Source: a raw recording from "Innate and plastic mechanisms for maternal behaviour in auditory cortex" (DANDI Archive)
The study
Isolated mouse pups emit ultrasonic distress calls, and virgin females can learn to retrieve them while co-housed with a mother and litter. The authors imaged excitatory or inhibitory neurons in the auditory cortex of females during tones, recorded pup calls and calls morphed in tempo, to ask how much call sensitivity is innate and how pup experience and oxytocin shape it.

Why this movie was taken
It is one of many recordings following animals from before co-housing to after retrieval, not chosen for what it shows. Mouse NV54 (C57BL/6 female) was imaged in vivo 6 days after first retrieving pups, while calls with changed intervals between syllables were played. The session name suggests versions of prototype call 71b. Sound times are not stored. One grey two-photon panel: a calcium indicator (type not recorded) in excitatory neurons, brighter as calcium rises with firing. The clip lasts 59.14 s (232 frames, about 0.26 s apart), taken from raw frames 220-453 of 2020. A 3-frame running mean (0.8 s) and light smoothing blur fast changes; contrast is fixed, gamma 0.7. Motion and bleaching are uncorrected. Scale and depth are not recorded; orientation may be rotated or mirrored.

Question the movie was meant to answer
Do excitatory neurons in this field change brightness while tempo-morphed calls are played, and if so which cells, when and for how long?

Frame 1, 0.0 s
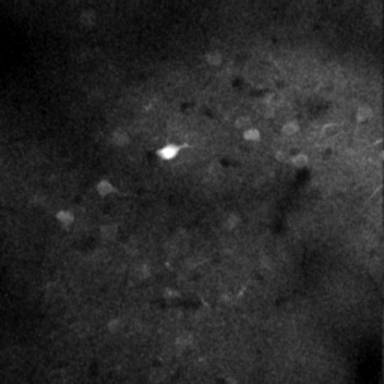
Excitatory neurons of the mouse auditory cortex are being filmed in a living female that began retrieving pups six days earlier. When such a neuron fires, voltage-gated channels admit calcium, which binds the indicator and brightens the cell; pumps and buffers then clear it, usually over a second or so, which makes the signal a slow, smoothed record of spiking. Thalamic and intracortical inputs carry sound to these cells, and local inhibition limits which ones fire. Pup calls are rhythmic trains of syllables, so changing the gaps between them tests whether a neuron depends on call tempo.

At this moment the population looks mostly quiet: about a dozen cell bodies rise only modestly above the diffuse glow of neuropil, the mesh of labelled dendrites and axons. One, with a dimmer centre, suggests indicator kept out of the nucleus, as expected in a healthy cell. Dark gaps are probably blood vessels, which lack indicator. One neuron far outshines the rest, its soma saturated and a process visible leaving it. It may be firing strongly, or it may hold excess indicator or chronically high calcium. A single frame cannot separate these; a fall in its brightness would favour activity.

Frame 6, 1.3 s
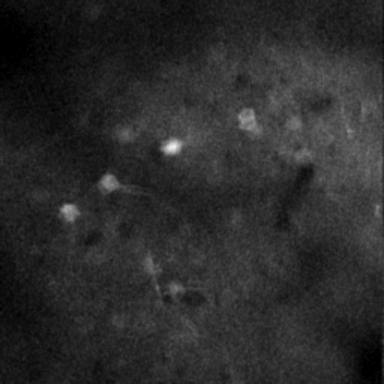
Several excitatory neurons brighten just as the cortex shifts, so part of the rise is probably firing and part may be motion. After a steady first half second, the labelled cells move together by roughly a third of a soma width, and the small vessels blur. In living mice, body movement or straining can push the brain against the skull; which occurred here is unknown.

The two left-hand neurons gain about three quarters in brightness, and the upper soma of a touching pair to the right of the brightest cell rises nearly fourfold. Moderate somata near the oblique vessel gap stay level or fall by up to a third. Blur dims cells rather than brightening them, which favours calcium entry in the rising ones, although a brief change of depth could add to it. A neuron and a dendrite-like process also appear lower down.

The brightest neuron dims by about a fifth and loses its process, and the pair's lower soma fades. Since blur alone could dim both, neither fall can yet be taken as calcium clearance.

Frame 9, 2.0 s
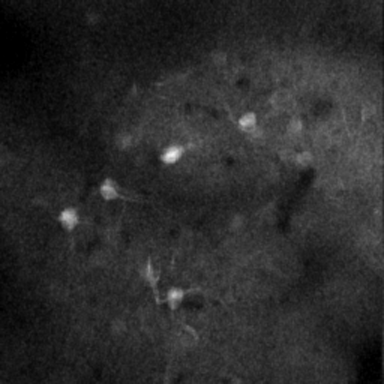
A neuron beside the lower vessel gap brightens strongly while the cortex is still moving, and firing is at least as likely as a change of focus. From 1.3 to 2.0 s its soma rises about two and a half times and several thin processes, probably dendrites, brighten with it, as expected if spikes carry calcium into the arbor. The leftmost neuron climbs too, and the upper soma of the touching pair stays bright, so several cells are active together. Movement or arousal could recruit such a group; a call could as well.

The cells shift together, by about a third of a soma width on the left and less on the right. Small vessel profiles that had blurred become visible again in their earlier places, though the lower gap beside the bright soma looks rounder, so a modest depth change remains possible.

The upper soma of the pair looks smaller and more filled as its lower partner fades, and averaging across moving frames blurs their shared edge. The brightest neuron dims further, but motion confounds that fall.

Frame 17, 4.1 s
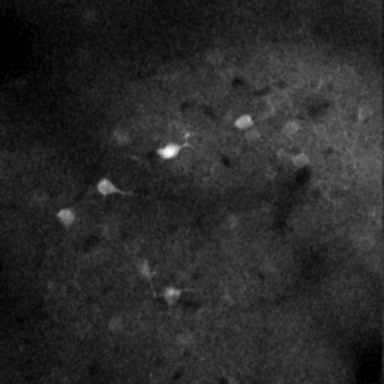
The tissue settles, and the neurons that lit up during the movement now begin to dim much as calcium clears. Most of the sideways shift ends by 2.8 s. The leftmost neuron falls from a peak near 2.3 s by about two fifths, and the neuron beside the lower vessel falls by about a third as its dendrites fade. The upper soma of the touching pair and the second left neuron stay bright, so the group does not dim together as it would if one plane were simply leaving focus.

The vessel profiles and the moderate somata near them are again recognisable in their starting arrangement. The brightest neuron recovers and regains its process as the image sharpens, which fits the end of blur. The second left neuron shows one thick, tapering process, probably a primary dendrite, in place of two thin ones; refocusing may explain that exchange. By about 3.3 s a fine process also links the touching pair to a bright spot beside the brightest cell, probably a calcium-filled dendrite of the active upper soma.

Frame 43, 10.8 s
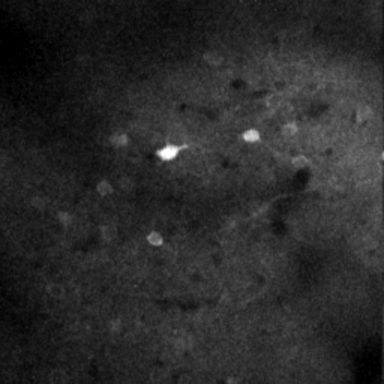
Two neurons now fire in a large, prolonged way while the imaging plane stays nearly constant. The lower soma of the touching pair starts to rise at about 4.9 s, saturates from 5.9 s to about 9.2 s and then decays in place, its dendrite brightening and fading with it. A neuron with tapering processes near the lower vessel rises at the same time, peaks near 6.4 s and is almost gone by 9 s. Two cells rising together suggest shared drive, perhaps a sound, though no sound time is recorded.

The other cells follow their own courses. The two left-hand neurons and the one beside the lower vessel keep dimming smoothly for several seconds, as calcium clearance predicts. A lower-centre ring-shaped soma, its dim centre probably the nucleus, rises at about 7.4 s and stays bright to the end of the interval. The brightest neuron dips until about 7 s and then recovers, with sharper processes, as if it fires again.

The vessel profiles and moderate somata keep the same arrangement. A neurite that becomes visible across the oblique gap is better read as a brightening process than as a vessel cut in a new plane.

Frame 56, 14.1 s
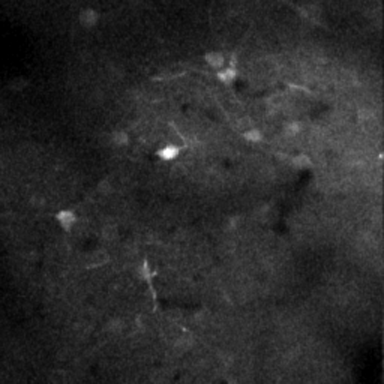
Several excitatory neurons show clear calcium transients. The topmost soma is already faintly present at 10.8 s. It begins to rise at about 11.0 s, peaks near 11.8 s with a dim, probably nuclear, centre, then fades over the next two seconds. Its fast rise and slower decay fit a burst of firing followed by calcium clearance, and nearby somata and vessels hardly change. The lower-centre neuron and the lower soma of the touching pair fade in place, also consistent with clearance.

Near 13.8 s a second group lights up almost together: the leftmost neuron, a cell beside the topmost one, and several thin dendrites, one of them branched. The vessel pattern stays the same and the tissue moves by less than a tenth of a soma width, so near-synchronous firing explains this better than a change of depth. Shared input could recruit the group, as could a small body movement. A thin, bent neurite brightens beside the brightest neuron in the same half second, probably a dendrite filling with calcium. Without sound times, none of this can be tied to a call.

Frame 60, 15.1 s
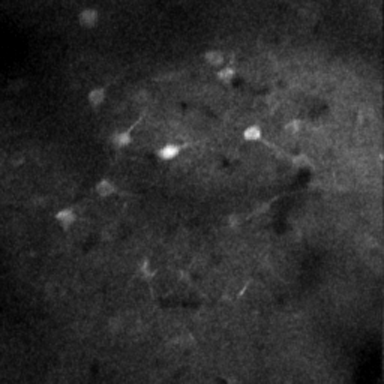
A wave of activity spreads to new neurons as the first group fades. Between about 14.3 and 14.8 s, the left neighbour of the brightest cell, a soma above it and a ring-shaped one below it all rise, each in place. The left neighbour's dendrite brightens with its soma, which fits spikes carrying calcium into it. Meanwhile the leftmost neuron, the cell beside the topmost one and the branched dendrite have passed their peaks and are fading. Vessels and the moderate somata near them keep their arrangement, so the exchange of processes reflects which cells are active more than a new plane of section.

The neuron to the right of the brightest cell, the lower of the touching pair, starts a steep rise after about 14.8 s and is still climbing at 15.1 s, with its dendrite. It began its previous large rise about ten seconds earlier. One repeat does not make a rhythm, but regularly timed sound could produce it. The brightest neuron dims slowly with little change in shape, probably as calcium falls.

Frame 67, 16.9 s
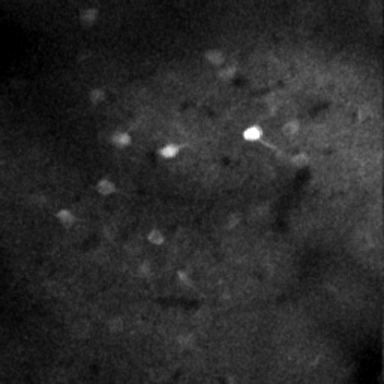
The neuron to the right of the long-brightest cell fires in a sustained way. Its soma holds its place and outline, saturates by about 15.4 s and stays there, while its near dendrite strengthens. Repeated spikes could keep calcium entry ahead of clearance, but saturation hides any fluctuation. This is its second large rise, about ten seconds after the first, in an unchanged vessel pattern.

The neuron near the lower vessel repeats its earlier partnership: its body and tapering processes brighten with the same timing, peak by 15.9 s, then fade. That two separated cells rise together twice at the same spacing suggests a common, regularly timed input, with sound an obvious candidate.

Above that lower neuron, the lower-centre ring-shaped soma is faint at 15.9 s, clear by 16.4 s with a thin process, and dimmer by 16.9 s, a probable short transient. The left neighbour and its dendrite dim together, and a neurite beside the oblique gap fades, as expected when calcium falls after the preceding burst of activity.

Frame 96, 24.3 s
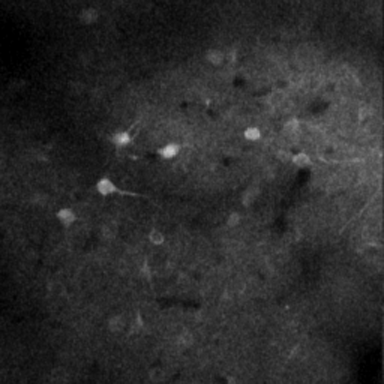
The neuron to the right of the long-brightest cell decays in place. It stays saturated until about 20 s, then dims to a moderate level by 23.0 s with little change in outline, as expected when calcium clears after prolonged firing. Its touching upper partner has its own transient meanwhile, rising at 17.7 s, peaking near 18.2 s and decaying over several seconds. A long arched process brightens at that peak and fades afterwards, probably a dendrite carrying the same calcium signal.

Other neurons take over in sequence. The topmost soma brightens briefly around 20.2 s with a dim, probably nuclear, centre. The long-brightest cell roughly doubles to a peak near 21.5 s, and its left neighbour follows by about 22 s, each with dendrites appearing as its soma rises. The neuron below that neighbour climbs at 23.0 s as its dendrite lengthens, then holds.

The vessels and steady somata barely change across these seven seconds, so the fine neurites that come and go on the far right are also best explained by activity. The staggered order argues against one population-wide response.

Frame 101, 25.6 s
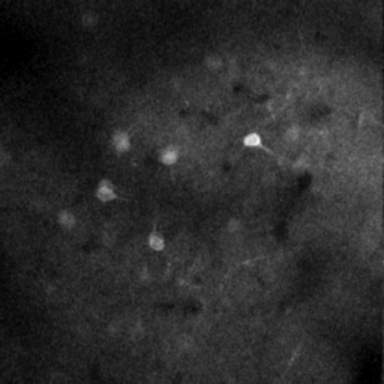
The cortex moves late in this interval, but some neurons change before or despite it. Between 25.1 and 25.6 s the somata shift together by about a third of a soma width and small vessels blur. The doubled edges of two lower somata are probably displaced frames averaged together. The long-brightest neuron, its left neighbour and the neighbour's dendrites are already dimming before the shift, as calcium clearance would predict, and blur then softens them further.

The lower-centre ring-shaped neuron rises about fourfold from 24.3 to 25.3 s, mostly while the vessels are still steady, with a process appearing above it. Firing is therefore the likelier cause, although its less distinct nucleus at the end may owe something to motion.

The neuron to the right of the long-brightest cell begins a third large rise at about 25.3 s, with its dendrite. Motion coincides with this onset, but blur would dim the cell rather than drive it upward, and the timing matches its earlier rises at a spacing of about ten seconds. Renewed firing at a regular interval is the better explanation.

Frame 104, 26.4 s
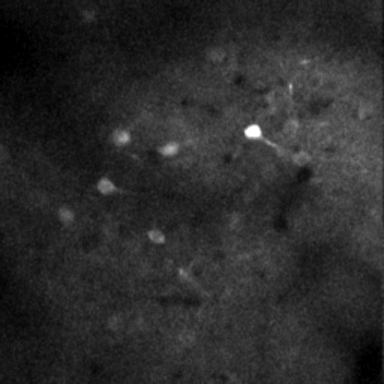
The cortex is still being displaced, yet two neurons repeat a response already seen twice. The neuron to the right of the long-brightest cell saturates from about 26.1 s as its dendrite thickens, and the neuron with tapering processes near the lower vessel brightens with it. The same two cells rose together about ten and twenty seconds earlier, so shared, regularly timed drive explains this better than chance refocusing, which would not select them on schedule.

Motion does limit what can be said of other cells. The labelled cells and vessel gaps move the same way, by about a third to half a soma width, more on the right than the left, so the tissue or the scan is distorted rather than simply displaced. Doubled somata at 25.9 and 26.1 s are displaced frames averaged together, and steady somata briefly dim with the blur.

By 26.4 s the fine vessels are sharp again in their earlier arrangement. The lower-centre ring-shaped neuron is smaller and dimmer and has lost most of its upper process. Calcium clearance may have begun, although motion could contribute.

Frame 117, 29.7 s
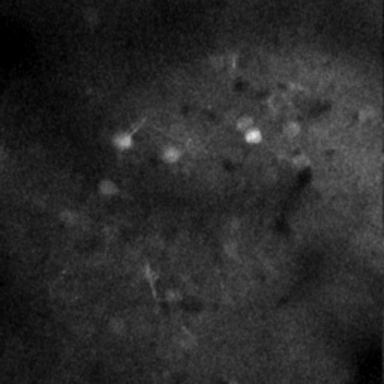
The neuron to the right of the long-brightest cell stays high after the motion stops, then decays as calcium clears. It is saturated until about 28.6 s while the vessel gaps hold steady, and by 29.7 s its soma and dendrite have both dimmed. Its upper partner rises separately at about 27.9 s and peaks near 29 s. The partner's appearance is thus a second cell's transient rather than evidence that the plane has changed. The neuron with tapering processes near the lower vessel has already peaked and faded.

The lower-centre ring-shaped neuron fades almost in place from 26.4 s with a time constant near two seconds, consistent with calcium clearance. A lower-right neuron with a probable dim nucleus appears by 28.2 s and is nearly gone by 29.7 s, a plausible brief transient.

The cells shift together by about a third of a soma width after 28.2 s. As they do, the left neighbour brightens with its dendrite and a branched neurite lights lower down. The small vessels keep their pattern, so these rises probably include firing, perhaps linked to whatever moved the brain.

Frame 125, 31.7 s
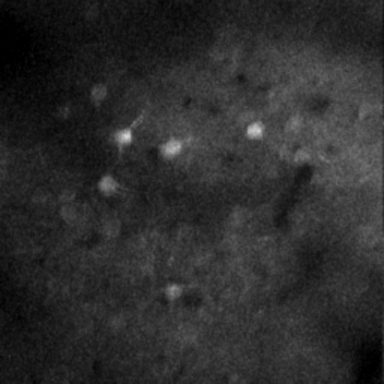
Several excitatory neurons fire within about a second and a half, around the time the cortex moves. The long-brightest neuron roughly doubles between 29.7 and 30.5 s and becomes sharp, then eases. The neuron beside the lower vessel gap rises at about 30.2 s with sideways neurites. The left neighbour climbs to a peak near 31 s, and the neuron below it follows by about 31.2 s, extending a thin process into view. A small soma just above the leftmost neuron lights near 30.7 s, and another stands above the left neighbour from about 31.2 s. The vessel profiles keep their arrangement, though some blur slightly, so a small depth change may modify these signals but is unlikely to create so many rises. Shared input, or a change of state with movement, could recruit such a group; which acted here is not shown.

The neuron to the right of the long-brightest cell keeps dimming slowly, by about a sixth, as its upper partner fades to a low level. Both fit calcium falling after their own earlier bursts.

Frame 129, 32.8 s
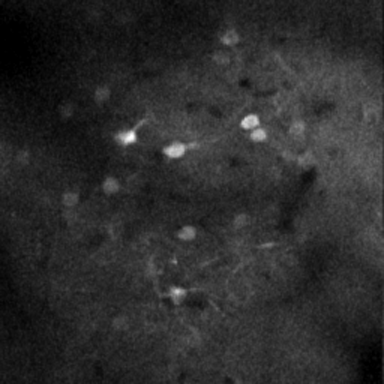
A further group of excitatory neurons fires as the brain makes its largest sideways excursion so far, near 32 s. A soma at the very top of the field and one in the lower centre both rise from low levels. They lie apart from the topmost and ring-shaped lower-centre neurons that were active near 8 to 12 s, so these are newly recruited cells. The earlier topmost neuron stands just below the new one and stays near its resting brightness.

The upper soma of the touching pair shows the strongest rise. It starts at about 32.3 s and is near saturation by 32.8 s, while its lower partner continues to dim slightly. The left neighbour reaches its highest level of the recording so far by 32.8 s, and the long-brightest cell's dendrite lengthens. The neuron below the left neighbour dims and loses its dendrite over the same time.

Movement reaches roughly two fifths of a soma width from the resting position and blurs the small vessels around 32.3 s. By 32.8 s they are sharp in the same arrangement while the newly bright cells remain, so refocusing alone does not explain them.

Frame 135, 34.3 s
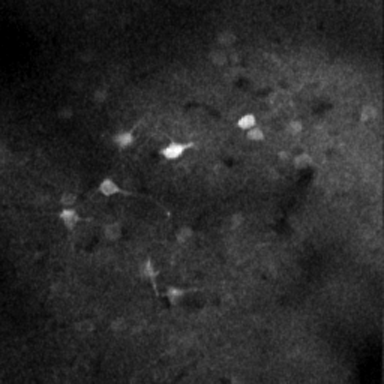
The neurons recruited near 32 s now lose their calcium signal while others take over. The new soma at the top and the lower-centre one fade in place; the lower-centre cell falls with a time constant near 1.3 s, as expected after a brief burst. The sideways drift is only about a sixth of a soma width, and the vessels keep their arrangement.

The touching pair's upper soma peaks near 33.3 s and begins to ease. The neuron beside the lower vessel and the small soma just above the leftmost neuron peak at about the same time. As that small soma dims, the leftmost neuron itself starts a strong rise from 33.8 s with radiating processes, so activity passes between two close cells. The neuron below the left neighbour brightens again, and a long, thin neurite fills as far as a bright spot, probably where it turns out of the plane.

The long-brightest neuron climbs in place to saturation by about 34 s while its left neighbour dims. Its dendrites brighten around the same peak, so a burst of firing is the best explanation.

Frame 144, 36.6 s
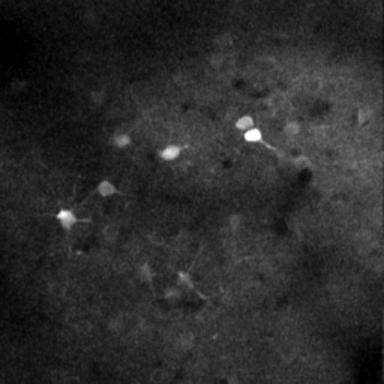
The lower neuron of the touching pair, the one that responds repeatedly, fires again. After dimming through 35.3 s it starts to rise at about 35.6 s and is saturated from 36.1 s, with its dendrite brightening. The upper partner, which rose near 32.3 s, dims only slightly. This is the lower cell's fourth large rise, about ten seconds after its third. The neuron with two oblique neurites near the lower vessel brightens with it, as it did on the three earlier occasions. Such regular timing in two separated cells is expected from repeated sound presentations, though the sound times are not stored.

Elsewhere, activity follows other timing. The leftmost neuron climbs through 36.4 s as several radiating dendrites brighten, while the small soma above it vanishes. The long-brightest neuron, its left neighbour and the neuron beside the lower vessel dim gradually, consistent with calcium clearance. The vessel profiles and steady somata hardly change, so processes that appear with their own soma are more likely filling with calcium than entering the plane.

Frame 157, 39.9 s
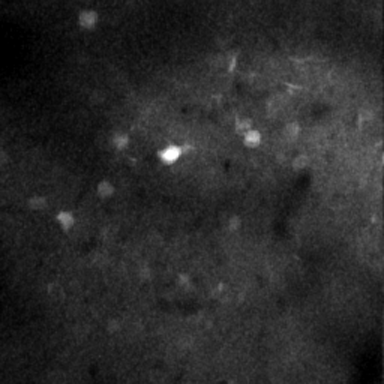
The repeatedly responding lower neuron of the touching pair completes its fourth response while other cells begin theirs. It stays saturated until about 38.7 s, then dims in place as its dendrite fades, as calcium clearance predicts. The neuron with oblique neurites peaks near 37.4 s and fades too. The leftmost neuron declines from its own peak with a time constant near three seconds, its radiating dendrites disappearing as the soma dims.

The long-brightest neuron climbs to saturation by 38.4 to 38.9 s with several dendrites, then stays saturated, which hides any decay. The lower-centre ring-shaped soma, its dim centre probably the nucleus, has a short transient near 38.4 s. A separate soma farther left also lights briefly, and branched neurites brighten on the far right. From about 39 s a cell far to the upper left brightens.

The vessel pattern stays unchanged through these events, so they are better explained by firing than by a depth step. A brief shared shift of about a quarter of a soma width begins only after about 39.6 s; it blurs small vessels and obscures fine neurites.

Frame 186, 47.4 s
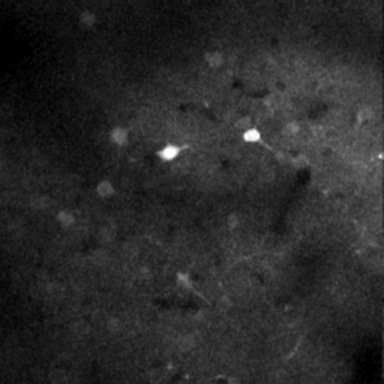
Excitatory neurons brighten one after another while the section barely changes, so firing is the clear explanation. The tissue returns from its brief shift by about 41.2 s, and from then the small vessel profiles, oblique gap and long-brightest neuron's process hold nearly steady. The topmost neuron leads, rising at 41.7 s to a peak near 42.5 s and decaying over several seconds.

In the touching pair to the long-brightest cell's right, the upper soma becomes a bright ring by 42.5 s, peaks near 43.0 s, then fades in place. Its lower partner dims until about 45.6 s, then climbs to near saturation by 46.3 s and remains bright, with a dendrite now visible. The neuron near the lower vessel rises with it. This is their fifth joint rise, again about ten seconds after the last, a rhythm that repeated sounds could impose.

The neuron below the left neighbour peaks near 43.8 s, and the left neighbour follows from 44.5 s with long arched neurites. Processes appear and fade with their somata, probably as spikes carry calcium into dendrites. Most of these cells therefore follow separate timing around one regular response.

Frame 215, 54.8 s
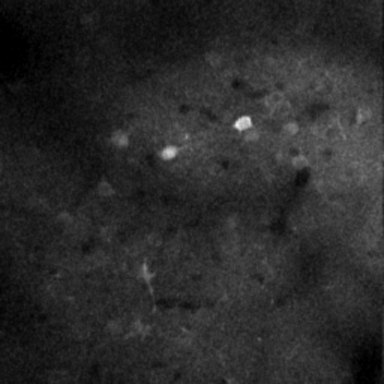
The touching pair of excitatory neurons trades activity again, now in reverse, as separate calcium transients in a steady plane. The lower partner leaves saturation by about 48 s and fades in place over about six seconds, its dendrite lost by 49.9 s. Clearance with a time constant near 2.6 s accounts for much of that decline, perhaps with some continued firing. The upper partner stays low to moderate until 54.0 s, then jumps to near saturation by 54.8 s with a slightly dimmer centre, probably its nucleus, while the oblique and small vessel gaps hold nearly steady.

The long-brightest neuron dims by almost half between 48 and 54.8 s, with a small rebound near 51 s, consistent with falling calcium. The neuron near the lower vessel fades together with the lower partner. A branched process nearby brightens at about 54.5 s. The ring-shaped soma above it shows near 49.9 s, nearly vanishes, then returns at about 52.5 s; two small transients are the likelier reading because neighbouring steady cells do not follow that pattern. Neurites on the far right brighten around 52.2 s, probably with activity.

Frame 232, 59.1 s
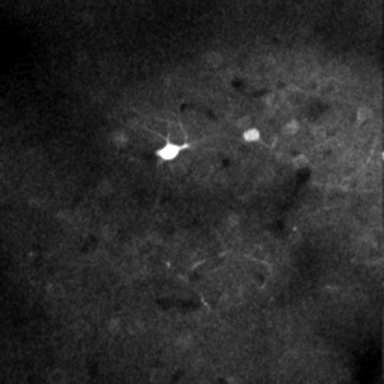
The long-brightest excitatory neuron fires two bursts. Its soma climbs in place to near saturation by 55.6 s as fine dendrites appear, eases while they fade, then saturates by about 58 s as the same dendrites return more strongly and stay visible. Spikes invading the dendrites would raise calcium along with the soma. The nearby moderate somata and vessel gaps barely change, so focus is a weaker explanation.

In the touching pair, the upper partner decays after its burst as the lower one rises with a dendrite from 56.1 s, saturates by about 57.1 s and then eases. This is the lower cell's sixth rise, and the neuron near the lower vessel again joins it, peaking near 57.3 s. Onsets spaced about 10.2 s apart over the whole minute point to a regularly timed drive, most simply the sound presentations. Which tempo was played each time remains unknown.

The lower ring-shaped soma rises from 56.1 s to a peak near 57.6 s, a plausible transient. Arched neurites lower down and on the far right brighten late. The long-brightest cell and the pair's upper soma keep no such schedule, so their activity may be spontaneous, state-dependent or selective.

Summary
Spikes in auditory cortical excitatory neurons admit calcium, which brightens the indicator until pumps and buffers clear it. Here most large changes are such transients: a rise within about a second, then a smooth decay with a time constant of roughly 1.3 to 6 s, in a nearly constant section. Vessels, which serve as activity-independent depth markers in other work (PMC7318612), and moderate somata near them keep their arrangement all minute. Processes brighten with their own somata, as calcium-filled dendrites would.

Real brain shifts came at about 0.8-2.8, 25.1-30, 31.5-35 and 39.6-41 s, up to about two fifths of a soma width. They blur the image and may briefly change depth. Groups of neurons fired around some of them, perhaps through movement or arousal.

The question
Yes, many excitatory neurons change. The lower soma of the touching pair rises six times, with half-rises at 5.4, 15.4, 25.9, 35.8, 46.1 and 56.6 s, about 10.2 s apart. It stays saturated for about 1.5 to 4.6 s each time, then decays over several seconds. A neuron near the lower vessel rises with it every time. In the same field five days earlier, during tempo-morphed calls, the same two cells repeat at this spacing. Such regularity very probably reflects the presentation of sounds, but sound times are not stored, so this is an inference.

Most other active cells do not keep this schedule: the long-brightest neuron, the pair's upper soma, the topmost neuron and the left-hand cells fire at staggered times. Several right-hand somata barely change. Tempo preference is not answered, because the order of the calls is unknown, averaging blurs syllable timing and saturation hides peaks.

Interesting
1. Two separated neurons share the 10.2 s rhythm while close neighbours ignore it, so the field may hold a few reliable responders among many selective or spontaneous cells. High confidence in the rhythm, moderate that sound drives it. Cells in a pup-naive female hearing calls show a similar cycle, so the rhythm itself is no evidence for learning. Test: align all 2,020 raw frames to sound times and sort by tempo.

2. The touching pair often alternates (correlation about -0.3 overall, -0.6 after 42.5 s), yet both are bright near 36 s. Different inputs explain this without competition; shared inhibition is possible. Low confidence in competition. Test: stimulate one cell while recording the other.

3. The long-brightest neuron's fine dendrites show at its strong peaks and fade with the soma. Backpropagating or dendritic spikes may fill the arbor; high soma-dendrite calcium coupling is known in visual cortex layer 5 neurons (PMC6974354). Moderate confidence in dendritic calcium, low in the mechanism. Test: fast dendritic imaging with somatic recording and a structural dye.

